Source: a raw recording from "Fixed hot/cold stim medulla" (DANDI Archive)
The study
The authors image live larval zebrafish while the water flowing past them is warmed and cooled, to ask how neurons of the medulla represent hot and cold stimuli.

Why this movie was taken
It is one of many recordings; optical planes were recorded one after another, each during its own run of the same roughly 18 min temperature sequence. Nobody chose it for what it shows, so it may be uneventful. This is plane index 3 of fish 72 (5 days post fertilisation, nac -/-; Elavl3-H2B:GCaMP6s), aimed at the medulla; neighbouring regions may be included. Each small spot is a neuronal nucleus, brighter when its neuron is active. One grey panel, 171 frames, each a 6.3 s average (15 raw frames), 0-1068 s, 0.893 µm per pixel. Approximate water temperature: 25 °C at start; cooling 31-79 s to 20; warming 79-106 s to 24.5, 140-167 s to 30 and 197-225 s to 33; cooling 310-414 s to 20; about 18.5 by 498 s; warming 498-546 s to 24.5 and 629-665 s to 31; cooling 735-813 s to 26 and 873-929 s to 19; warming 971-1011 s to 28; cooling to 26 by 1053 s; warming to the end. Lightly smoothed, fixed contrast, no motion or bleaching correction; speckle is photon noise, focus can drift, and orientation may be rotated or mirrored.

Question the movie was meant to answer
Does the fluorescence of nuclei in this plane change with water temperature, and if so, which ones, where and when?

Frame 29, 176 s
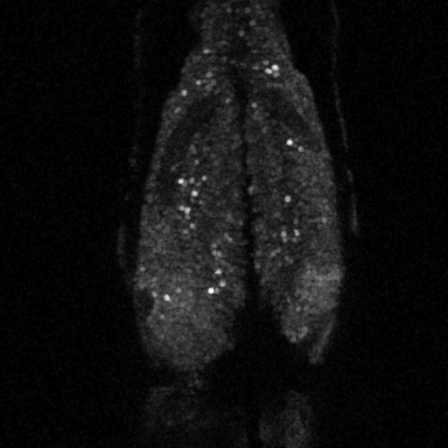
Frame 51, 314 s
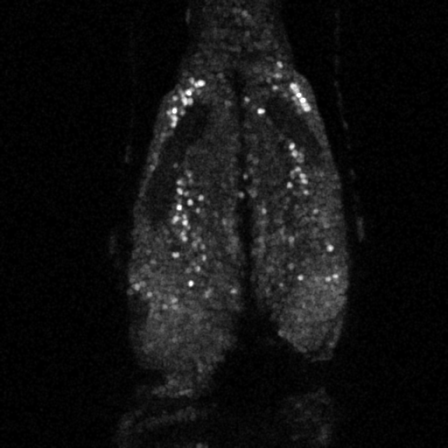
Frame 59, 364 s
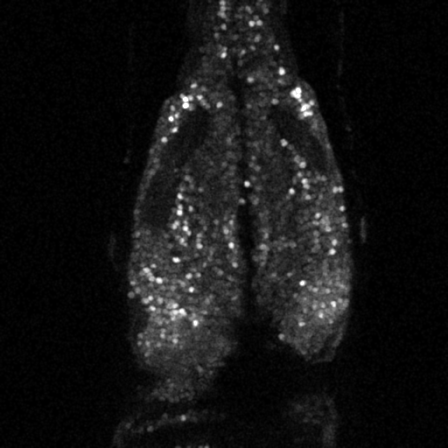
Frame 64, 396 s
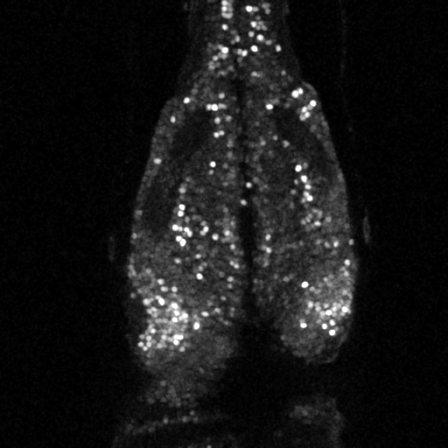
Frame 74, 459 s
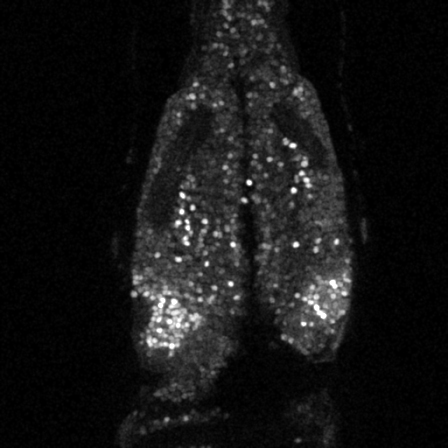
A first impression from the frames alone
Matched-position medial cells brighten near the end of warming and fade over tens of seconds. The same small arrangement appears to return at 176-182, 660-666, 697 and 1037 s, when the tissue has the same warm, narrowed outline. Ordered by time from the end of warming, it is strongest at 660-666 s (-5 to +1 s), moderate at 176 s (+9 s), and weaker at 182 s (+15 s), 1037 s (+26 s) and 697 s (+32 s). The notes add that it is bright at 1018-1024 s (+7 to +13 s). This ordering over three warmings fits a warming-linked signal blurred by slow nuclear GCaMP decay better than a purely motor event, and answers my objection that activity after warming ends rules out a rate response.

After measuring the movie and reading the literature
Few hindbrain cells bright around end of warming
In one young zebrafish, about five nerve cells near the midline of the hindbrain were bright around the end of four warmings and dimmer afterwards, but heating also moves the brain through the plane of focus, so whether these cells follow warming, warmth or movement remains untested.

What decides the question could not be tested here: there is no tail record, no depth-corrected volume, and no second movie that reaches these cells. So the cause is open.

What is seen is narrower. About five left medial hindbrain nuclei are bright around the end of 4 of 4 warmings that ended near or above 28 °C and reached their depth, and dim at 559-572 and 1037-1043 s. These five were picked for brightness in three of those warmings.

Heat moves the brain through focus. A depth coordinate computed without the group follows warming rate with a 31 s lag (r=0.84), and the shift is about one plane step or more. Any cell at this depth would therefore tend to show after warming. Depth alone is still unlikely to be the whole story. At depth 0.43-0.45 versus 0.42, all five are brighter at 1012-1018 than at 1037-1043 s. The 23 left medial nuclei differ by +0.81 (p=0.0005), while 146 others differ by +0.09.

Other measurements go against the reading. The group fades significantly in 2 of 3 warmings (176 vs 189 s, p=0.21), and one of those two is favoured because nuclei and template came from 666-672 s. Against the 559-572 s control, the group is higher in only 1 of 4 episodes. The right-hand partner is never significant. Brightness against time from offset gives rho -0.54, p=0.09 in 11 frames, and 1 of 5 cores versus 9 of 105 lateral nuclei fall below -0.6. The reader's order fails for the core: 698 s exceeds 1037 s.

Rate and level are not separated. The clean fade at 1018-1037 s overlaps cooling. At a steady 31.4 °C the core is 3.63 at 666 s, 4.67 at 685 s and 3.65 at 691 s, and drops to 2.69 only as depth changes too. Fade constants (22, 11, 7 s) cannot judge the slow-indicator idea. A motor part is possible: at 660 s nine further nuclei jump within one frame that shows mild streaking, although drift can streak too.

Could processing have made it? Each frame averages 15 raw frames over 6.3 s, which blurs motion and onsets but cannot make a 19 s difference. The whole run was used except 11 final raw frames. Display is 8-bit; few pixels saturate (at most 0.1% in sampled frames), though peaks may be clipped. Single-plane imaging without motion correction is the real risk.

Temperature-velocity, swim-related and mixed cells are known in this animal and indicator (PMC10310322). New, at most, are place and timing of about five cells in one fish.

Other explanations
1. Thermal focus drift alone (0.15). For: depth tracks lagged warming rate, r=0.84; residual tilt is possible; local alignment of the left group is poorer late (0.64-0.67) than at 1012-1018 s (0.73-0.77). Against: core 4.98 vs 2.22 at depth 0.43 vs 0.42; 146 other nuclei hardly change.
2. Motor or mixed thermal-motor activity (0.3). For: at 660 s nine nuclei outside the core rise in one 6.3 s frame (1.90 to 3.88) and fade to 2.22 by 691 s; that frame has mildly reduced vertical detail (z -3.6), as have frames at 94, 214 and 987-999 s, near widespread bursts at 101 and 999 s. Against: no such flag at 163-189 s; flagged frames at 528 and 547 s have no medial flare, though depth is less well matched. Fast drift also causes streaking, so this is not a tail readout.
3. Warm temperature level seen through moving focus (0.25). For: bright frames are at about 27-33 °C, dim ones at 24.6 and 26-26.7 °C; the 698-704 s drop comes with depth loss. Against: 4 of 5 cores and the left group are lower at 691 than at 666-672 s at nearly constant temperature, a comparison biased by how nuclei were chosen; at 31.4 °C the core is 2.69 at 704 s (depth 0.38) but 3.73 at 170 s (29.7 °C, depth 0.39).
4. Adapting or rate-like warm response (0.3). For: fading after offset in 2 of 3 group comparisons. Against: rho p=0.09; only one warming has a hold; 3 of 4 group comparisons with 559-572 s are null.
5. Slow H2B:GCaMP6s decay may lengthen any of these. Fade constants of 22, 11 and 7 s are too few-pointed, and depth too unsteady, to test it.

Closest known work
PMC10310322 (opened by passages), eLife 2023, MINE: two-photon H2B:GCaMP6s imaging of larval zebrafish with random heat stimuli and tail tracking. Reports stimulus clusters responding to the velocity (increasing or decreasing) or acceleration of temperature, behaviour-driven neurons enriched in hindbrain, swim-start neurons enriched in medial hindbrain, and mixed thermal-motor neurons; it cites Haesemeyer 2018 for rate-of-change neurons and 2019 for temperature integration (neither opened). Same: animal stage type, indicator, both the thermal and the motor reading. Differs: laser heating, whole brain, tail recorded. Left as new: only the location and timing of about five cells in one fish under slow flow ramps, cause unknown.
PMC12151342 (opened in part): behaviour and models of mixed thermal-motor neurons; no new medullary imaging in the passages read.

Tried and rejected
Rigid registration with fixed spots gave a large group effect (left 3.66 at 666 s) but loses nuclei as tissue deforms. A first local tracker using a maximum projection missed the brightest nuclei and found 10 of 243 rising in all three warmings against 21 of 243 in the opposite direction, a result against any general effect; it was replaced by templates from three separate warmings. The three-warming contrast map was not selective: main movie 120 clusters, opposite contrast 137, control times 88. Streak ratio as a swim detector was not accepted, because fast drift lowers it too. The earlier draft called the 23 nuclei unselected and treated the fade at 31.4 °C as evidence against a level response; both were too strong and are withdrawn.

